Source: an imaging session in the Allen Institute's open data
# A ten-degree glance decides which cortical cells see a moving patch

One neuron in this mouse's primary visual cortex looks unreliable. Shown a small patch of moving dots, it sometimes fires hard and sometimes stays silent. In fact it is very precise. When the eye rested to the left, the cell answered on 122 of 124 trials. When the eye rested about ten degrees further right, it answered on 18 of 128. When moving dots filled the rest of the screen, it almost never answered, wherever the eye pointed.

That cell is the extreme case of a wider pattern. The upper layers of visual cortex reported the motion of a large background robustly. Their report of a small object was fragile: it depended on where the eye lay, on what surrounded the object, and on what had been shown half a second earlier. All measurements come from one session in one animal, and the mechanisms offered are interpretations.

## The circuit and the experiment

An animal in motion must tell a moving object from the flow of the scene behind it. Cortical neurons are well placed to help. Each is driven from a small region of the visual field, its receptive field, and is restrained or encouraged by what lies around that region.

A six-month-old male mouse, head-fixed on a running disc, watched a screen with no task. Its excitatory neurons carried the calcium indicator GCaMP6f, which brightens when a cell fires. Two-photon imaging followed 557 cells in layer 2/3, at two depths between 111 and 238 µm in each of four areas. There were 144 in primary visual cortex (V1), 216 in the lateromedial area (LM), 145 in the rostrolateral area (RL) and 52 in the posteromedial area (PM).

The first 18 minutes held receptive-field mapping, gratings and blank screens. Then came 2,024 one-second trials of dots on black, half a second apart. A trial showed a central patch alone, a uniform field, or a patch moving differently from its background. In about half the trials only 60% of the dots moved together, and in a few all moved at random. The patch was probably about 25° wide. The mouse ran on 15% of the dot trials.

Where the cells looked matters for everything that follows. At the usual eye position, the typical receptive field in V1 and LM lay about 15° left of the patch centre, near its rim, and only a quarter of their mapped fields were centred inside it. Fields in PM lay down and to the right, and those in RL lay far outside the patch. Differences between areas here are therefore partly differences in viewpoint.

## A moving background suppresses many of the cells that see the patch

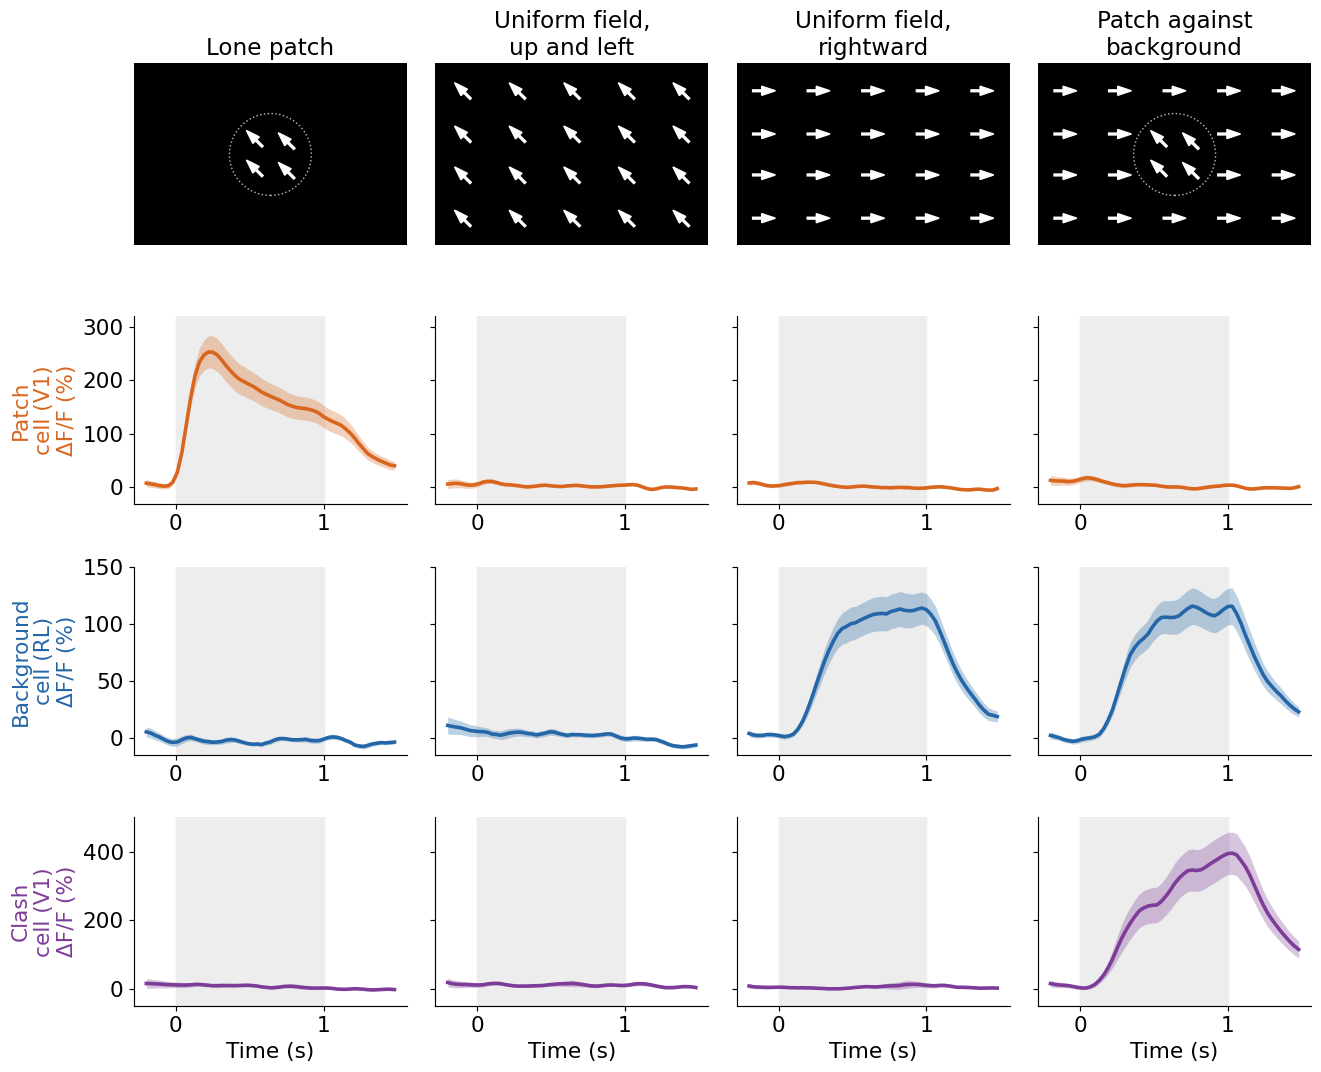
The figure shows three unusually clear cells meeting the same four displays, with activity given as the percentage rise in fluorescence (ΔF/F). The middle cell illustrates the standard result. Across the four areas, 42% of cells were tuned to the direction of the background. Together the cells identified which of four directions it took on 95% of held-out trials. They identified the embedded patch's direction on only 24%, where guessing among eight gives about 13%, and on 43% when it was limited to the same four. Much of that gap may reflect how few cells looked at the patch.

About 120 cells in V1 and LM responded to the lone patch, and the median one kept two thirds of its activity with a uniform field. The top cell belongs to the two in five, called patch cells here, which responded reliably less once a background was added. V1 held 13 and LM held 35. With a uniform field, the median patch cell kept a quarter of its activity, and 14 of the 48 kept under a tenth when a background was present. The suppression held up in trials not used to pick the cells. One superficial LM cell brightened by more than 50% on 339 of 396 lone-patch trials and on none of the 1,628 trials with a background.

Patch cells mostly signalled that something small was there. Only 8 of the 48 were tuned to its direction, and dots moving at random drove the group as well as dots moving together. A background running opposite to the patch gave no reliable relief, leaving 21% of the response against 25% for a uniform field.

A full screen of dots is also brighter than a patch, and it constricts the pupil. But suppression was already present in the first quarter second, before the pupil closed. The V1 patch cell in the figure also preferred small gratings to large ones on a grey screen, by at least forty to one, so for that cell size is what counts.

Other work has shown that somatostatin interneurons pool excitation across a wide stretch of layer 2/3 and inhibit pyramidal cells more as a stimulus grows (Adesnik and colleagues, Nature, 2012). Inhibition pooled from cells of every preferred direction would give the direction-blind suppression seen here. Some of it may also be inherited from the retina and thalamus.

## Gaze hands the patch from one set of cells to another

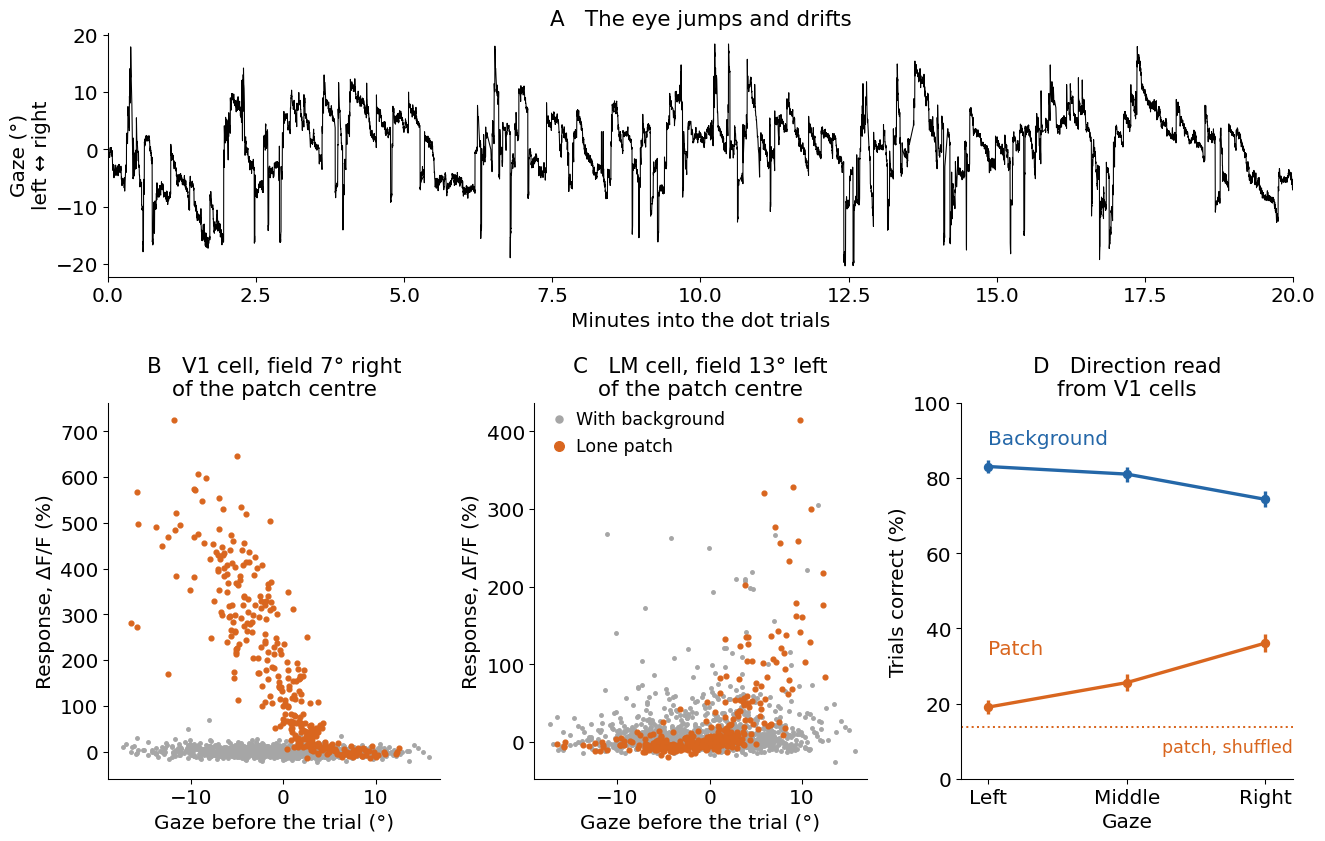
The eye did not hold still. During the dots it jumped about ten times a minute, typically by 7°, and drifted between jumps (panel A). The middle 90% of its horizontal positions spanned about 18°. Receptive fields travelled with it: during mapping, 78 of 84 well-mapped cells shifted the same way as the eye moved. That shift also supplies the scale in degrees used here.

For the V1 cell of the opening paragraph, eye position just before the stimulus predicted 77% of the trial-to-trial variance in its response to the patch, on held-out trials (panel B). Running, pupil size, time in the session and the preceding display together predicted only a few per cent. The cell's field lay 7° right of the patch centre, so a leftward glance carried it onto the patch. Its response was 17 times larger in the leftmost third of eye positions than in the rightmost third. An LM cell with its field 13° to the left did the reverse, responding over 30 times more when the eye turned right (panel C).

Gaze influenced 31 of the 48 patch cells. The median patch cell responded about four times more on one side than the other, yet so erratically that gaze predicted only about 2% of its variance. Eleven of the 31 had well-mapped fields, and in ten the favoured gaze was the one that moved the field toward the patch. Opposite preferences in different cells, each matching the cell's own geometry, are hard to explain by arousal or by movement of the brain. The simplest mechanism is that the image slides across the retina, and that small fields with strong surrounds can turn a modest slide into an on-off switch.

This could make distant cells look coupled. The V1 cell and the extreme LM cell described earlier rose and fell together across lone-patch trials, with a correlation of 0.62, the highest of any pair of patch cells. With gaze accounted for, the correlation was 0.20. On lone-patch trials, the pattern of active cells in V1 and LM was enough to locate the eye with a median error of 1.4°, against 3.4° for always guessing its usual position.

Gaze also set how much this piece of V1 knew about an embedded patch (panel D). Its cells identified the patch's direction on 19% of trials with the eye to the left and 36% with the eye to the right, which brought their fields toward the patch. Shuffled trials gave 14%. The gain held in still trials, with small and large pupils, and in both halves of the dot trials. It was not a general improvement, because accuracy for the background fell from 83% to 74%. LM showed a weaker trend the same way.

Not every cell followed the eye. One strongly responding LM patch cell was not predicted by gaze at all, and responded almost six times more when the mouse ran.

## A rare cell fires only when two motions clash

Once a background was present, the patch's direction still mattered to 17% of V1 cells and 9% of LM cells. It mattered to only 2 of the 197 cells in RL and PM, which is the number expected by chance. Conflict had no general advantage. In V1 and LM, 20 cells preferred a patch that opposed the background and 27 preferred one that roughly agreed with it.

The bottom cell of the first figure is a striking exception. This superficial V1 neuron barely responded to a patch moving up and left, or to a field moving right. Shown the two together, it gave 21 times the sum of the separate responses, measured on trials not used to find its favourite pairing. Its fluorescence climbed through the whole second. The response survived in still trials and far exceeded the signal in the surrounding tissue. Six other cells gave roughly three to seven times the response to the parts, though only one of them did so securely.

Five other pairings, on rightward or upward backgrounds, drew one to two thirds of the cell's best response. But it was no general detector of conflict. Reversing both motions of its favourite pairing keeps the angle between them, yet this cut its response to 2%. It too depended on gaze, responding about 30 times more with the eye to the right than to the left, though each estimate rests on fewer than 20 trials.

A reasonable guess is that the cell straddles the patch's border and needs two differently tuned inputs, one from each side, to cross threshold. Its receptive field could not be mapped, so this remains untested. Selectivity so bound to direction and position would fit the finding that mice, unlike primates, are poor at picking out figures by opposing motion alone (Luongo and colleagues, eLife, 2023).

## The previous display changes the answer to the patch

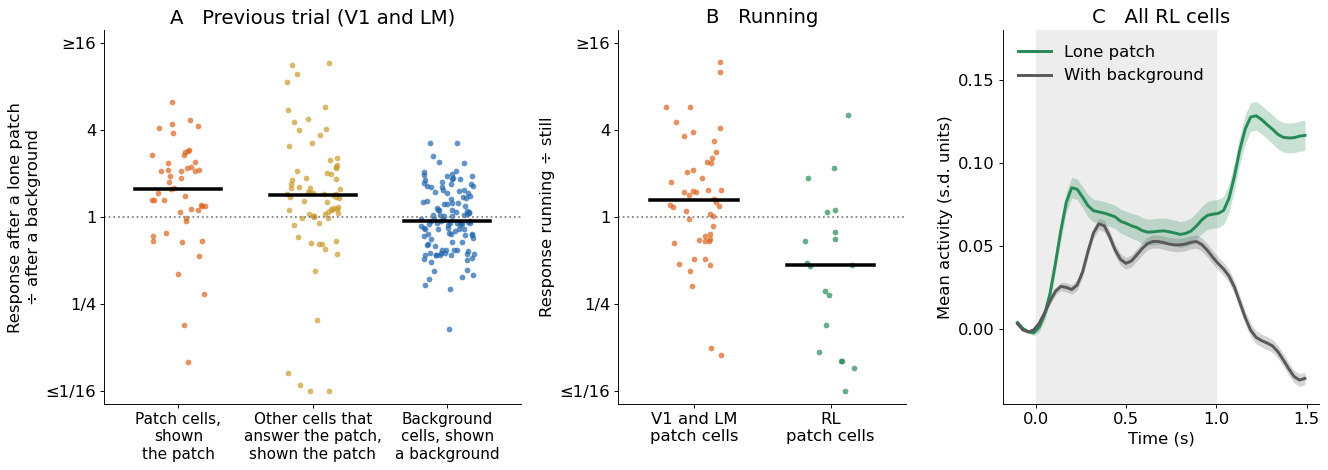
Patch cells in V1 and LM responded a median 1.5 times more strongly after a lone patch than after a display with a background (panel A, where each dot is a cell and bars mark medians). The change went this way in 36 of 48 cells, though not in the V1 cell of the opening paragraph, and shuffled trial orders gave ratios of only 0.8 to 1.2. It held in still trials and after allowing for gaze. The memory was short: the display two trials back gave no such boost.

The effect followed the stimulus rather than the kind of cell. The 71 other cells that answered the lone patch gained about as much, with a ratio of 1.4. Responses to a background gained nothing, with a ratio of 0.9 in the cells that preferred one. Nor did direction-tuned cells in V1 and LM respond measurably less when a background direction was repeated.

One reading is that the background's suppression outlasts the half-second gap. A simpler one lies in the eye. After a dim lone-patch trial the pupil was 50% wider, and the retina was presumably less adapted to light. Allowing for pupil size removed between about half and nearly all of the effect, so light may well be its main cause. Calcium left over from the previous response could also inflate the next. The session shows that a bright field weakens the answer to a small patch that follows it, but does not show that cortex is responsible.

## RL responds to a patch outside its receptive fields

All 23 mappable RL cells had fields centred at least 29° from the middle of the patch. Yet the lone patch raised mean RL activity about as much as a whole screen of dots did (panel C). About twenty RL cells qualified as patch cells, though at least two seemed to be answering the end of the preceding background. The area carried almost no information about the lone patch's direction, scoring 15% where chance was 12.5%.

RL then responded again when the patch vanished. Twenty-three cells brightened at that moment, only two of which were patch cells, and five cells supplied two thirds of the rise. V1 and LM had offset cells too, and V1 as a whole rose briefly, but only in RL did the population step upward and stay there. The end of a background display produced a fall instead.

Running set these responses apart from those in V1 and LM (panel B). It raised the median patch cell in V1 and LM 1.4-fold. It cut the median RL patch cell to 0.45 of its resting response, with about three quarters of the cells declining.

RL may receive a coarse signal that something has appeared or gone elsewhere in the scene, through long-range cortical or thalamic input that is most effective at rest. Alternatively, light scattered from a bright patch on a black screen may act as a faint flash over the whole retina. The lack of direction information suits both accounts. Only four of these patch cells could themselves be mapped, so some of the rest may simply have very large fields.

## The resting cortex bursts, and later rings

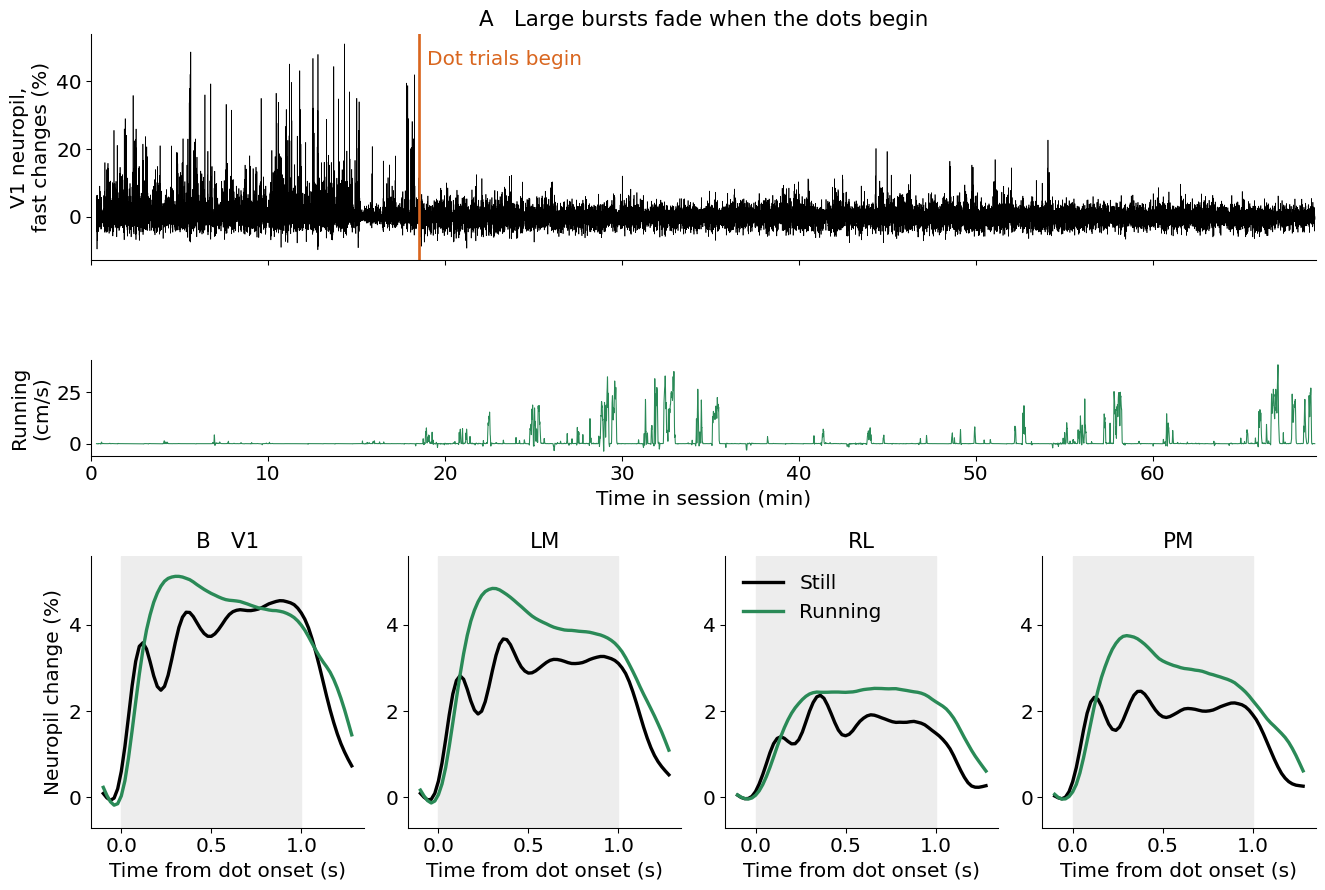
Before the dots began, the mouse almost never ran, and its cortex produced large, brief bursts. They were clearest in the neuropil, the mesh of axons and dendrites between cell bodies. In V1, 125 bursts exceeded 15% of baseline fluorescence in 18 minutes, and the largest reached 51% (panel A). Each lasted only one or two imaging frames, roughly 0.1 to 0.2 seconds. About two thirds coincided with a burst in LM, and a similar share with one in RL, against about 5% by chance. They occurred on a black screen too, so they needed no visual drive.

With the dots, the bursts in V1 all but stopped. It produced none for 26 minutes and only six in all. Counting only time when the mouse was still, the rate fell from 7.4 to 0.18 a minute, so running itself does not explain the change. The few late bursts fell in a long stretch with little running. RL, which burst most often, slowed from about 13 a minute to one.

The likeliest reading is that a drowsy, synchronised cortex was roused, whether by the dots or simply at about that time. The bursts had already paused once, near minute 15, when the pupil widened before an unchanging screen. There is a caveat. Epileptiform events have been reported in some mice carrying this indicator transgene, including one of five with this genotype (Steinmetz and colleagues, eNeuro, 2017). The bursts here graded smoothly from small to large, with no separate class of giant events, but without electrical recording an abnormal origin cannot be excluded.

A gentler rhythm persisted during the dots. When the mouse was still, a background set all four areas ringing together, with peaks about 0.11, 0.36 and 0.63 seconds after onset, or roughly four a second (panel B). The dots moved steadily and supplied no such beat. Cell bodies showed the same dip between the first two peaks. During running the response became one smooth rise. Neuropil fluctuations in this frequency range were two to three times larger at rest, and among still trials they were largest when the pupil was small.

This resembles the 3–5 Hz oscillation known from electrical recordings in mouse V1, which has been linked to the loop between thalamus and cortex (Einstein and colleagues, Journal of Neuroscience, 2017; Nestvogel and McCormick, Neuron, 2022). A shared thalamic drive would explain the common timing across areas. The ringing did little harm to the main message, since the cells identified the background's direction on 95% of trials whether the mouse ran or rested.

## Neighbours share little

Cells within 60 µm of each other across the cortical surface differed in preferred background direction by 92° on average in V1 and 87° in LM. Random mixing gives 90°. Their trial-to-trial fluctuations were also nearly independent. In LM the mean correlation fell from about 0.02 within 50 µm to 0.01 beyond 200 µm. RL showed a similar decline and V1 no reliable one. Depth made little difference: 45% of superficial and 55% of deeper cells in V1 and LM were tuned to background direction, a gap within chance.

This fits the known intermingling of preferences in rodent visual cortex, where cells with different inputs sit side by side. It also puts the gaze result in proportion. Typical neighbours shared almost none of their variability, while two exceptional cells in different areas shared a great deal, largely because both depended on the same glance.

